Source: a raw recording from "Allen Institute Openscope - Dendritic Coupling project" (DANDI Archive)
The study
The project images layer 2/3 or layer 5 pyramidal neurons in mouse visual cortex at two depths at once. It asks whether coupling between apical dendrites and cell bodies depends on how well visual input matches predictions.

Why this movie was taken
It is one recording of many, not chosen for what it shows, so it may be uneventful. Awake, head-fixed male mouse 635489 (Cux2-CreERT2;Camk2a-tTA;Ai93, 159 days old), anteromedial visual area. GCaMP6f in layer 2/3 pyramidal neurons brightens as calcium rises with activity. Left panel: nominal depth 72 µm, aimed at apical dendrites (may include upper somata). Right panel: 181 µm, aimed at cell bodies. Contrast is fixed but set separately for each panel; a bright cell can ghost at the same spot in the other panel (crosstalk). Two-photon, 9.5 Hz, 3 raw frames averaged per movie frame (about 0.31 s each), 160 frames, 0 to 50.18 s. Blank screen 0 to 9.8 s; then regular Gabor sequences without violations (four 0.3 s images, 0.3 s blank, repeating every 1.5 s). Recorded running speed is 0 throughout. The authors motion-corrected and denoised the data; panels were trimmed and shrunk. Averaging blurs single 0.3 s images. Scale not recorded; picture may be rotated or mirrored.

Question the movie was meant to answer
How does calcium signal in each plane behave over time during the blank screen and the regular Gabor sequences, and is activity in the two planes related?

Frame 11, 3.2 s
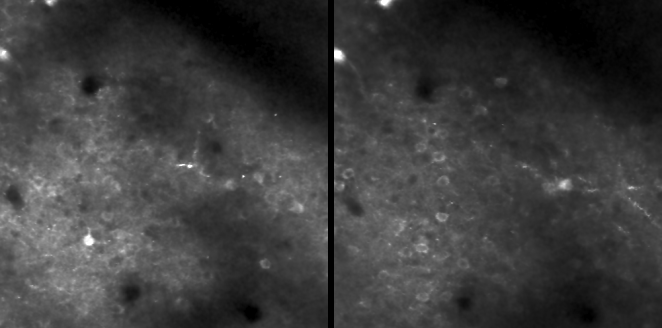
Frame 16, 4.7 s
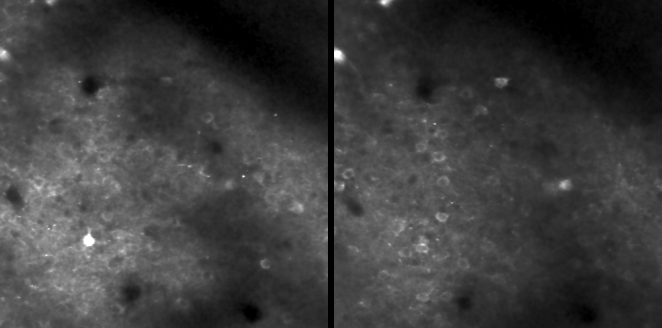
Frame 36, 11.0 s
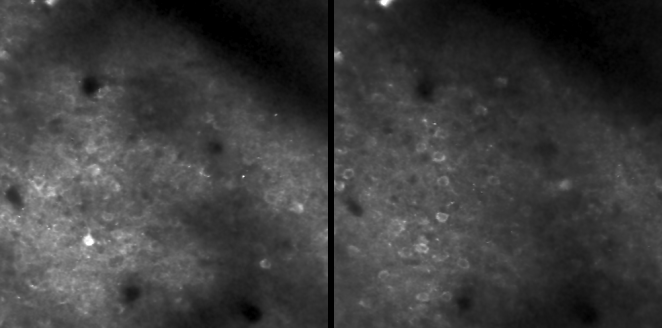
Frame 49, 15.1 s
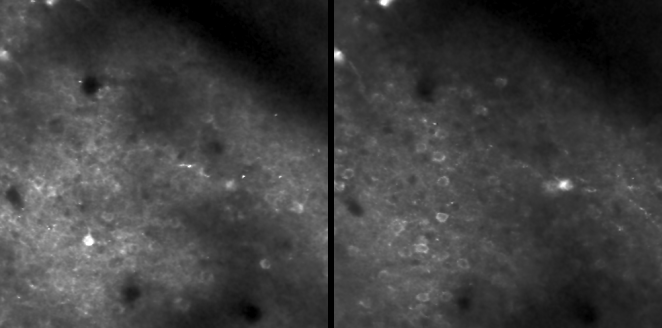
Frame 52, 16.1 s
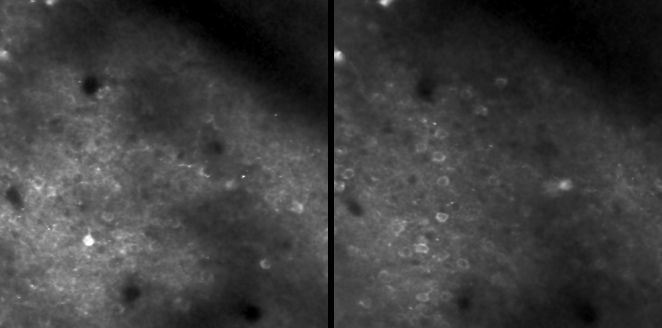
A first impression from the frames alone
Bursts may recruit different amounts of the arbor, seemingly alternating full and partial. Seen in the sampled frames: the side branch is clear at 3.2, 17.0, 24.3 and 34.1 s but weak or absent at 15.1, 21.5 and 30.0 s, although the main shallow segment is bright in all seven. Far deep dendrites are also most extensive at 3.2, 24.3 and 34.1 s and sparse at 21.5 and 30.0 s. Bursts at 15.1 and 17.0 s differ within two seconds, so slow focus drift is a poor explanation. Inference: spike number, branch excitability or recovery after a strong event may gate invasion. The strict alternation was noticed afterwards, rests on seven events and could be chance or frame timing.

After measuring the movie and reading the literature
Bigger calcium bursts light more dendrite branches
In one brain cell, seven strong calcium bursts lit its visible branches to differing degrees, mostly because some bursts were bigger overall, with a few branches departing from that rule for reasons this recording cannot settle, and no dependable full/partial alternation.

Two tests the claim needs could not be run: axial motion was not recorded, and the raw, un-denoised frames are not available. The movie averages three denoised frames, so processing could have produced part of the branch differences. It is a 50 s excerpt with seven bursts of one neuron, too few to test burst order.

The first reader thought bursts recruit different amounts of the arbor, alternating full and partial. The first half holds in this neuron. With every frame used, the side branch ranges from noise level at 15.1 s (38, quiet SD 41) to 542 at 24.3 s, and 3 of 7 bursts (3.2, 24.3 and 34.1 s) recruit most. Alternation does not hold: the zigzag appears in 2 of 10 branch regions by integral and 3 of 10 by peak, and the burst at 17.0 s, called full, is the weakest on average. No relation to the previous burst, the interval or resting soma level was found, at low power.

Most of the variation is one of size. All 10 non-overlapping regions load with the same sign on one axis carrying 66% of the variance, against 39% after shuffling; the side branch is predicted by the other regions with r = 0.92. Two small somatic events hardly enter the dendrites. A second cell, over eight events, shows the same size dependence (rank correlation 0.93 proximal, 0.76 distal). Spread of strong spiking into thin branches would explain this, but spikes were not recorded, so that mechanism is inferred.

Size is not all. Twelve of 70 values depart from it by more than three quiet-time SD, an overstatement because signal noise and model misfit are ignored. Two far deep regions fall to noise between 15.1 and 17.0 s; one curled process is silent at 3.2 s; far deep 3 is excessive there. Measurements against a biological reading: one of six focus landmarks changed at 15.1 and 30.0 s, far deep 3 and curled 1 are poorly predicted by the rest and may belong elsewhere, and the 'deep left branch' is probably crosstalk from the main shallow segment, so no reciprocal gain is shown. Lateral motion was at most 0.15 px, and no branch had appreciable events outside bursts.

The two other movies of this mouse gave no comparable burst series. The nearest paper opened, PMC6974354, reports amplitude-dependent loss of events from soma to tuft in layer 5; PMC8979587 and PMC6821494 cover branch differences in layer 2/3. What is left is a one-cell layer 2/3 example in area AM, a new case of a known kind. The dataset record reports nothing at branch level.

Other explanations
1. Alternation or recovery after a strong event: about 4%. For: side-branch peaks zigzag, 3 of 10 ROIs by peak, 2 of 10 by integral. Against: the rest do not; recruitment vs previous burst rho 0.00, vs interval rho -0.41 (p=0.42), vs pre-burst soma rho 0.11; n=7, low power.
2. Axial motion: about 10% as main cause, 30-35% for part of the residual. For: z was not measured; 1 of 6 landmarks changed at B and F. Against: 5 of 6 did not; shared size axis.
3. Denoising, motion correction or 3-frame averaging by authors or movie makers: 10% as main cause, 20-25% for part of the residual. Integrals reduce the averaging problem but cannot undo a denoiser.
4. Far deep 2 and 3 belong to another sometimes co-active neuron: about 25% for those branches. Against: no appreciable events outside the bursts.
5. Crosstalk: does not make the side branch (e.g. E 246 in its plane vs 81 at the same place in the other). It probably does make the 'deep left branch', which lies at the same x,y as the main shallow segment, with zero-shift pattern correlation 0.65-0.84 in 7 of 7 bursts. That ROI is withdrawn as evidence.

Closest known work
Nearest: PMC6974354 (Francioni 2019; passages opened). Same: awake mouse visual cortex, two depths; small somatic events attenuate with amplitude and distance. Differs: layer 5 V1; sibling tuft branches r=0.92, branch-specific transients under 3% and mostly the smallest. Left as new: only that a layer 2/3 cell in AM shows the size dependence, with some branches missing from strong bursts, in 1 cell.
PMC8979587 (Landau 2022; passages opened). Same: layer 2/3 branches lacking spike-evoked calcium beside responsive sisters; most respond to 5-spike bursts. Differs: slice, fixed branch property.
PMC6821494 (Kerlin 2019; passages opened). Same: mostly global events, branch-compartmentalised amplitudes in L2/3 dendrites in vivo. Differs: motor cortex, population statistics; already allows local modulation within global events.
PMC10860604 (passages opened): same programme, no paired cells.
PMC13475495 (search opening only): two dendritic event types in CA3.

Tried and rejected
- Strict alternation: 2 of 10 ROIs by integral, 3 of 10 by peak.
- Previous burst, interval, resting soma level: no relation, low power.
- My earlier 'reciprocal' reading of B versus C: rejected. The deep left branch is probably crosstalk, and the main segment's rise is only 1.5 SD; what remains is a fall in far deep 2 (-6.8 SD) and 3 (-3.8 SD), with R_r2 also -2.6 SD.
- My earlier 'stable landmarks' statement: narrowed, 1 of 6 moved at B and F.
- Lateral motion and 2 px displacement: do not explain the differences.
- Raw soma peak as drive: up to 37 display pixels saturate.
- Proximal shallow segment: no burst signal.
- Stimulus phase: onsets scattered over the 1.5 s cycle, one burst in the blank; no locking claimed.

